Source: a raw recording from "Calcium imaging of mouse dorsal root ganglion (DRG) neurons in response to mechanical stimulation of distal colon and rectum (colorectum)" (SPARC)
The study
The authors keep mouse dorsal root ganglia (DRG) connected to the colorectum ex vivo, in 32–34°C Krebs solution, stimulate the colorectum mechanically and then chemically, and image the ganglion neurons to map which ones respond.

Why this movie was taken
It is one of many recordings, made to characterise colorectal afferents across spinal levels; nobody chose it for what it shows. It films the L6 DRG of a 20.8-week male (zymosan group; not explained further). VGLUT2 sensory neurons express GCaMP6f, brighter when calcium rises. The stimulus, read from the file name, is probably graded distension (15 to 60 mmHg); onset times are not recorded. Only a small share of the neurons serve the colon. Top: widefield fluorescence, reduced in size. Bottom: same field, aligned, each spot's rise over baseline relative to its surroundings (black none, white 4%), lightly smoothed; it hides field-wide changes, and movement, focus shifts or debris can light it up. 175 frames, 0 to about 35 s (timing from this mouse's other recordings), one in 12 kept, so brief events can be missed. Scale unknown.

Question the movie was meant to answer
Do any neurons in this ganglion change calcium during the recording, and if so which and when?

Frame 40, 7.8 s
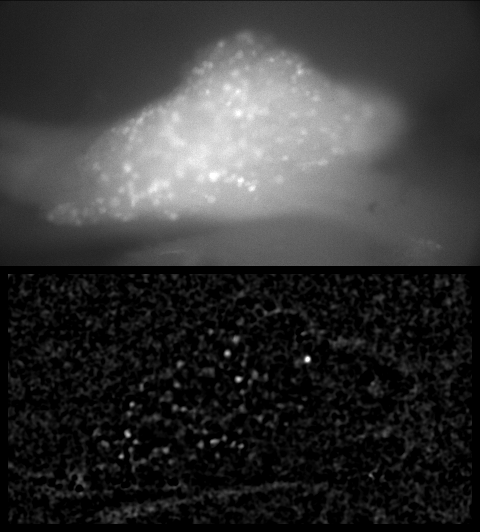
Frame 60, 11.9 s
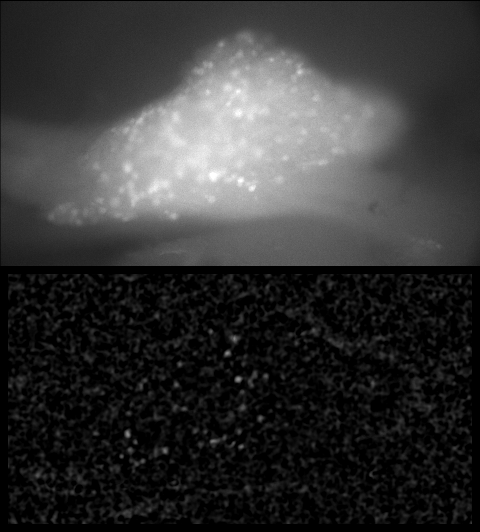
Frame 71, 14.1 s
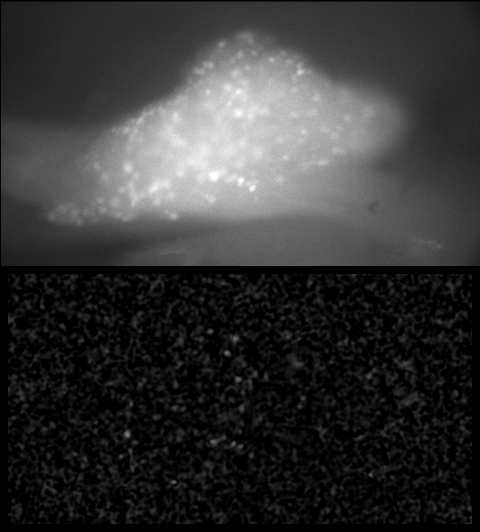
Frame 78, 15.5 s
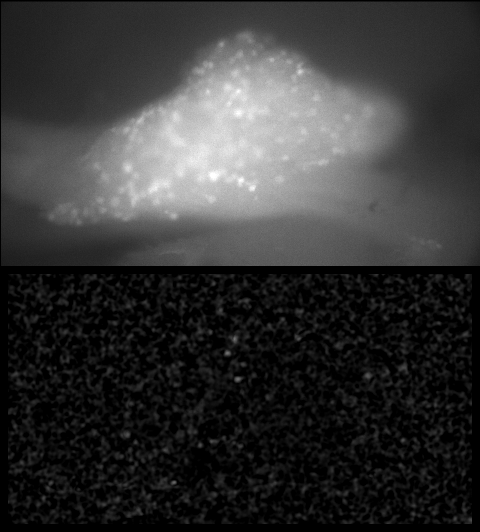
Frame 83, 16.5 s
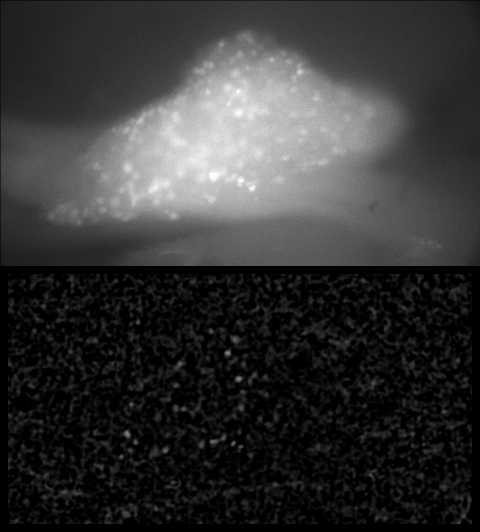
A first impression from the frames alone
One neuron turns on and off in step with four presumed distension steps. Seen: the soma is absent at 4.8 s, present at 5.8 to 9.9 s, gone at 10.9 s while the adjacent pair stays bright, back at 11.9 s, and still present at 16.5 to 16.9 s. Its second rise occurs as neighbours dim, so shared focus change cannot explain it. From the notes' measurements, onsets at about 5.0, 11.5, 17.9 and 24.4 s are spaced about 6.4 s apart and each plateau lasts about 5 s. Inference: a slowly adapting, low-threshold colorectal afferent. Caution: in the rise panel the soma is only a faint smear at 18.5 to 22.7 s and lies among dark bodies with pale rims at 24.7 to 29.4 s. The third and fourth plateaus therefore rest on signal corrected against blurred neighbours, and only the first two are plain to the eye.

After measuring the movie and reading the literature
One neuron follows the first colon distension steps
In a mouse ganglion kept connected to the colon, one spot the size of a nerve-cell body (1 of 215 measured) brightened and dimmed with the first two tissue displacements thought to be colon inflations, probably with the third, while the fourth cannot be told apart from a focus shift.

The tests that could not be run come first: there is no pressure log, no full-resolution stack and no recording time for the companion file. And the test the first reader named as decisive, correcting plateaus 3 and 4 for focus, came out mixed. With focus weights learned only outside the steps, one or two components leave steps 1 and 2 intact, weaken step 3 and turn step 4 negative; three components restore all four. Fits that include the steps give four plateaus of about 3-3.6%, unmatched by 214 other somata, but those fits assume steps. So the first reader's caution was right: two plateaus are shown, a third is likely and the fourth is unresolved.

The ganglion is tugged at each distension, and black borders left by the depositors' alignment record four displacements of about 5 s, each larger than the last. This matches the group's published steps of 15, 30, 45 and 60 mmHg for 5 s each, by inference. In raw intensities the target has the largest rise of 215 somata at onsets 1 and 2, the deepest fall at the first offset and the third deepest at the second. At onset 3 it rises while most neighbours fall, with 7 of 214 higher. The last three edges have the right sign but are not exceptional. The active spot is one soma-sized place for all four steps within about 1 px, and about 3 px from the bright soma the reader pointed to.

The likeliest reading is a colorectal afferent that responds from the smallest distension. 'Slowly adapting low-threshold' goes further than the evidence. Sustained fluorescence is not sustained firing, as the authors themselves warn. The spot also rises modestly during one of two shear movies, which would make it muscular-mucosal, and rises once at 33 s with no step.

The full pattern does not repeat in any of three other distension movies. In the same ganglion at another focal plane the same place responds only at the two strongest steps, and blur does not hide the missing ones. That is either a shifted threshold or two cells stacked in depth, since the microscope can record two planes at once. The evidence conflicts, and I claim neither.

Cells responding to all four pressures are a named and counted class in PMC6513768 and PMC7991386. Nothing new is established: this is one cell in one recording, ordinary for this preparation. The practical value is the stimulus clock hidden in the borders, and a warning that large distension steps shift focus enough to make corrected plateaus depend on the model.

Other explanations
1. Focus or movement artefact for the whole pattern: about 3%. AGAINST: steps 1 and 2 have little focus change and the target is first of 215 at both onsets. For step 4 alone it is a live rival, about 40%: FOR, two linear models predict more brightness than was seen; AGAINST, the raw trace dips with the focus jump and then rises while neighbours keep falling.
2. Two overlapping cells sharing the steps: about 10%. FOR: the active spot is 3 px off the visible soma. AGAINST: the four map peaks agree within about 1 px.
3. Ongoing activity coinciding with steps: about 4%. FOR: an unprompted rise at 33 s. AGAINST: onsets at steps 1 and 2 match the clock within about 0.3 s, and both offsets follow.
4. Neuron excited by tugging of nerve or ganglion rather than by the colon: about 5%. FOR: the ganglion moves at each step. AGAINST: the smallest tug gives a full response. Not excluded.

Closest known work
Nearest: PMC6513768 (Guo et al. 2019, opened in parts). Same: VGLUT2/GCaMP6f mouse, ex vivo colorectum and L6 DRG, same 5 s pressure steps; 34% of L6 colorectal afferents are LT-muscular and 18.4% muscular-mucosal, both responding at all four pressures; the Fig. 3B caption describes such recordings. Differs: zymosan-group mouse here, no pressure log, fourth step unresolved.
PMC7991386 (Bian et al. 2021, opened in parts): same classes in 456 neurons, same two-plane imaging and movement problem.
Left as new: nothing established. Only the mismatch between the two focal-plane files is unexplained. Searches found no closer case (other hits not opened).

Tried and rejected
- My first report called all four plateaus real; the off-step-only focus fit does not support that for step 4, so the claim is narrowed. The same fit on the static-soma ROI already put step 4 below baseline with 1-2 components.
- ROI on the visible bright soma: mixes in a focus-dependent soma.
- Residual shifts as clock: the file is already integer-aligned; border width used instead.
- Simultaneity of Lyr1 and Lyr2: not settled.
- Grading with pressure: no claim, since step-4 size depends on the correction.
- Could processing have made it? The bottom panel's neighbour correction could produce plateaus 3 and 4, and is not used as evidence. Steps 1 and 2 are in the deposited-intensity top panel without correction. Reduced size mixes overlapping cells and cannot tell one from two. Keeping 1 in 12 frames (0.2 s) cannot create 5 s plateaus but hides onset detail and single spikes. The depositors' integer alignment leaves sub-pixel jumps, re-registered here; they do not follow steps 1 and 2.

